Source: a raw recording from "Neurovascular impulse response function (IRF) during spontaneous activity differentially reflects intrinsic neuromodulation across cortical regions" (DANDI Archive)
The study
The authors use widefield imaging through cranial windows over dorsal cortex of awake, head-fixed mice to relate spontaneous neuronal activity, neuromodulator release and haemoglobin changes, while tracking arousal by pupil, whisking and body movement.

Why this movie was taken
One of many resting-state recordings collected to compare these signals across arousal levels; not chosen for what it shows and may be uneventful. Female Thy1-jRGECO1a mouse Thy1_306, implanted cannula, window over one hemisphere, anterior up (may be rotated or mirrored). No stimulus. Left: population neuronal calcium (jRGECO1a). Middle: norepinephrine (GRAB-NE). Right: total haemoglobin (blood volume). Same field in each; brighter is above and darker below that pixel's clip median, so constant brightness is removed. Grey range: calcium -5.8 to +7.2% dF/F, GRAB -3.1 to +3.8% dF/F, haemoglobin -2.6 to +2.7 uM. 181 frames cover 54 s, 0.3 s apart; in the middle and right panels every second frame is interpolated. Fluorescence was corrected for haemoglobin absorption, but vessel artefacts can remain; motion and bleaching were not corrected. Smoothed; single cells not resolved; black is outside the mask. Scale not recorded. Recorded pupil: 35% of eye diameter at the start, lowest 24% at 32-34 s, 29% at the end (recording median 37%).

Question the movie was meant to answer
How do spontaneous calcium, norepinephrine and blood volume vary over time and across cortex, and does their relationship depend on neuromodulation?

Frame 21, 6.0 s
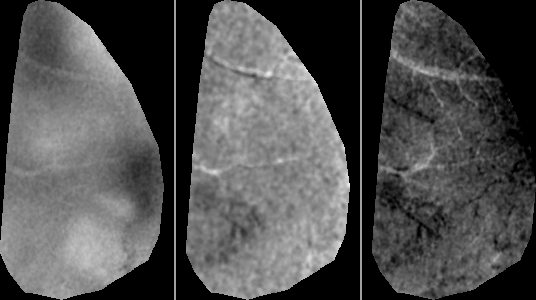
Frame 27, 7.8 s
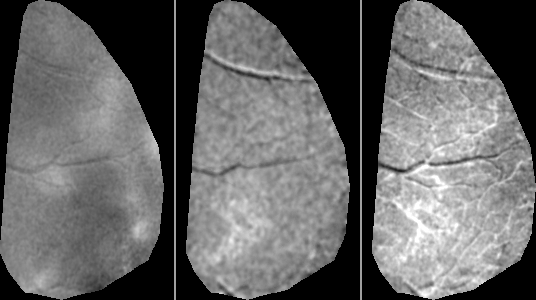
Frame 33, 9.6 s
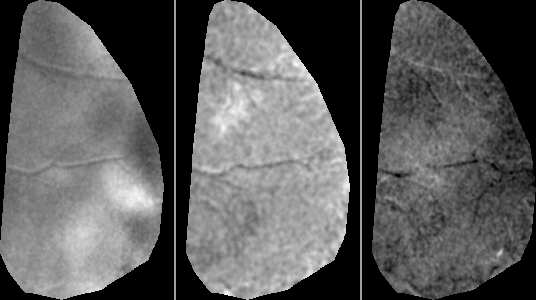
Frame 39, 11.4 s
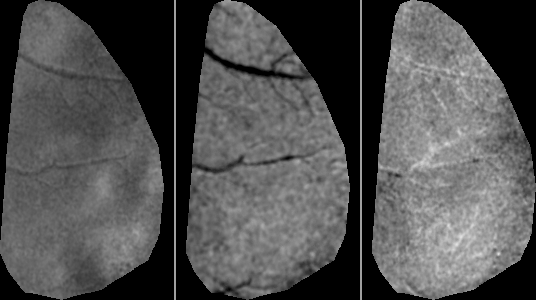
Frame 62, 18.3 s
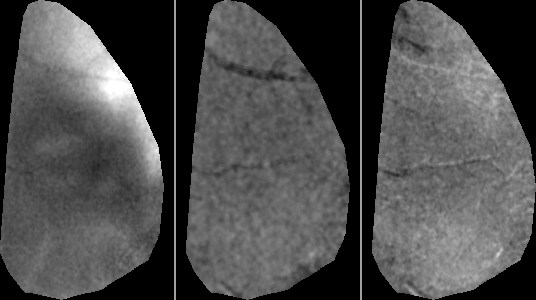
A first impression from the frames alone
Two distant small foci repeatedly fire together, often while the lateral cortex between them is low. Seen: the medial focus and the posterolateral-edge focus are active in the same frames at 4.5, 7.5-7.8, 33.9-34.5, 49.2 and 50.4-50.7 s, more loosely at 39.9 s. Lateral cortex is below its median at 7.5, 33.9 and 50.7 s. The notes describe each site but not the pairing. Counterexamples: the medial focus is active without the edge focus at 9.0 and 45.3 s, and at 54.0 s the edge focus is bright with only weak medial activity. Inference: a long-range pair, possibly a medial parietal or retrosplenial site and a temporal association or auditory site, as in default-mode-like networks described in rodents, acting in opposition to lateral somatosensory cortex. Shared input, for example from movement or its sounds, is an alternative.

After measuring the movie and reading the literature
Edge spot and medial patch flicker together
In three resting mice, a small spot at the back outer edge of the cortex, possibly hearing cortex, tends to brighten together with part of a patch nearer the midline, and the outer spot is usually brighter when the mouse whisks; the cause is untested, and the outer cortex between them is not reliably dim at those moments.

Two parts of the claim need separating. The opposition to lateral cortex fails: lateral cortex is significantly low during joint activity in 1 of 8 hemispheres, and not in this clip. The tests needed to name the areas or cause (atlas registration, tone and touch mapping, behaviour at 10 Hz, the full recording) could not be run.

The pairing itself is real. The two sites correlate at 0.60, and at 0.40 after removing the global signal, beyond every circular shift; 0.30 remains without the named frames. A medial partner chosen on one half of the clip predicts the other half (0.47, 0.52). It is better described as a correlation than as discrete paired firings: strict joint frames at the first site barely exceed chance, though they do at the better-placed partner (16 against 8.2).

It repeats in 6 of 6 hemispheres of two other mice (12 of 12 held-out tests), but only partly in the same mouse's more active session, where one half fails. In all, 15 of 16 half tests pass. The pair is not exceptional everywhere: it exceeds 95% of same-distance pairs in 4 of 8 hemispheres.

Processing is an unlikely source. Vessel-like components and local GRAB and haemoglobin signals leave calcium pairing at 0.31 or more in 8 of 8. However, GRAB and haemoglobin pair too in the other two mice, so the lack of GRAB pairing here is not a general argument. Partner sites in a check were chosen from the same data; only a check is held out, and only for the medial site.

By position, the edge focus is probably auditory or temporal cortex, and the partner the posterior part of a limb/trunk body-map patch bordering parietal cortex: inference only. The edge focus rises with whisking in 7 of 8 hemispheres, the partner in 6 of 8, not significantly in this clip. Pairing persists in still bins in 8 of 8 and after partialling binned behaviour in 7 of 8; the exception is the same mouse's active session. With 2-s behaviour, brief twitches are not excluded.

The nearest opened paper, PMC13326863, shows whisking-linked twitches represented in auditory cortex neurons. What is left is the medial partner and still-bin coupling; two motif papers that may show it were not open, and the source paper was not found. I conclude: ordinary resting co-fluctuation, partly movement-linked, in three mice; a default-mode-like opposition is poorly supported.

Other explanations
1) Default-mode-like retrosplenial/parietal-temporal pair opposing lateral somatosensory cortex: about 12%. For: long-range, bilateral, present in still bins; after GSR lateral cortex is negative to the medial site in 7 of 8 hemispheres, -0.13 to -0.53, though GSR itself favours negative values. Against: lateral low in joint frames in 1 of 8; medial peak lies away from the midline; edge focus rises with whisking in 7 of 8.
2) Movement or its sounds as the sole cause: about 20%. For: whisking relation in 7 of 8; coarse 2-s behaviour cannot exclude twitches. Against: still-bin pairing in 8 of 8, partialled pairing in 7 of 8.
3) Vessel motion or haemoglobin: about 4%. For: in the other two mice GRAB (0.47-0.73) and HbT (0.38-0.83) also pair after GSR at these sites. Against: calcium pairing stays at 0.41-0.70 after vessel components and 0.31-0.74 after local GRAB+HbT, 8 of 8. No pairing in GRAB in the main mouse, so the absence in GRAB is not a general argument.
4) Nothing specific, only broad spatial structure of resting activity: about 4% for no pair at all, but the partner being a patch rather than an isolated focus is likely. Against: centre-surround 0.24-0.58, p<0.05 in 8 of 8. For: percentile above 95 in only 4 of 8; centre-surround at first-choice broad medial sites -0.65 to 0.11 in the other movies.

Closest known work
Nearest opened: PMC13326863 (passages read): brief whisking bouts come with whole-body twitches and pupil dilation and are represented in a subset of auditory cortex neurons. Same: a (probable) auditory site linked to whisking. Differs, and left as new here: the medial partner site and its coupling in still bins.
PMC10592480 (passages read): Thy1-jRGECO1a widefield resting correlation maps across behavioural states. Same: indicator, method, resting activity not all explained by overt movement. Differs: no such pair in passages read.
PMC11136495 (passages read): two-photon mesoscope including auditory cortex; whisk/walk correlations in nearly all areas, twitch-aligned groups called preliminary. Differs: no such pair in passages read.
PMC5328594 (passages read): spontaneous widefield and spike-triggered maps; area list includes trunk, parietal, auditory, temporal association. Differs: pair not seen in passages read.
PMC3220684 (passages read): rat fMRI default-mode-like network with retrosplenial, parietal and temporal association cortex. Differs: cingulate seed, haemodynamics.
PMC11116703 (passages read): widefield ICA; no auditory component group.
PMC12934715 (passages read): default-mode model, simulation only.
PMC11177117 (passages read): jRGECO1a/GRAB widefield method.
PMC7332290 (passages read): hindlimb seed and movement-correlation maps; auditory site not seen in passages read.
PMC3928052, PMC6596702: not open; these motif/module papers may already contain the pair.

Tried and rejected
Lateral opposition: rejected as a rule (1 of 8). Movement-only account: first suggested by 2-s-bin correlations of centre-surround signals with body movement (0.62, 0.61), not sufficient. Isolated medial focus in every animal: rejected at first-choice sites (-0.65 to 0.11); positive once the posterior part of the patch is used. Same-mouse active movie: GSR 0.12, p=0.10, at the first medial site; split half 0.21, p=0.21; 0.33 at the main-movie partner, 88th percentile.
Selection caveats: a check seeds come from the named frames; partner sites in checks come from the a check maps of the same movies, so their p values are optimistic; the edge sites were not held out. The right edge seed of Thy1_288 was moved from (213,265) to (189,288) by hand after a check. Lateral sites in bilateral movies were picked automatically by variance in a box, one at its anterior limit (70,25), so they may not match the main lateral site. No correction for multiple tests.
Processing: median subtraction does not change correlations; grey clipping affects about 0.2% of pixels at each end; smoothing of 0.8-1.5 px is far below the roughly 90 px separation. GSR can create negative and clustered correlations, but raw values agree. Calcium was sampled every third 10 Hz frame, so fast pulsation could alias; a mirrored focal pattern is not expected from that, but I did not test it. A 54-s excerpt of a 10-min recording cannot give long-term rates.

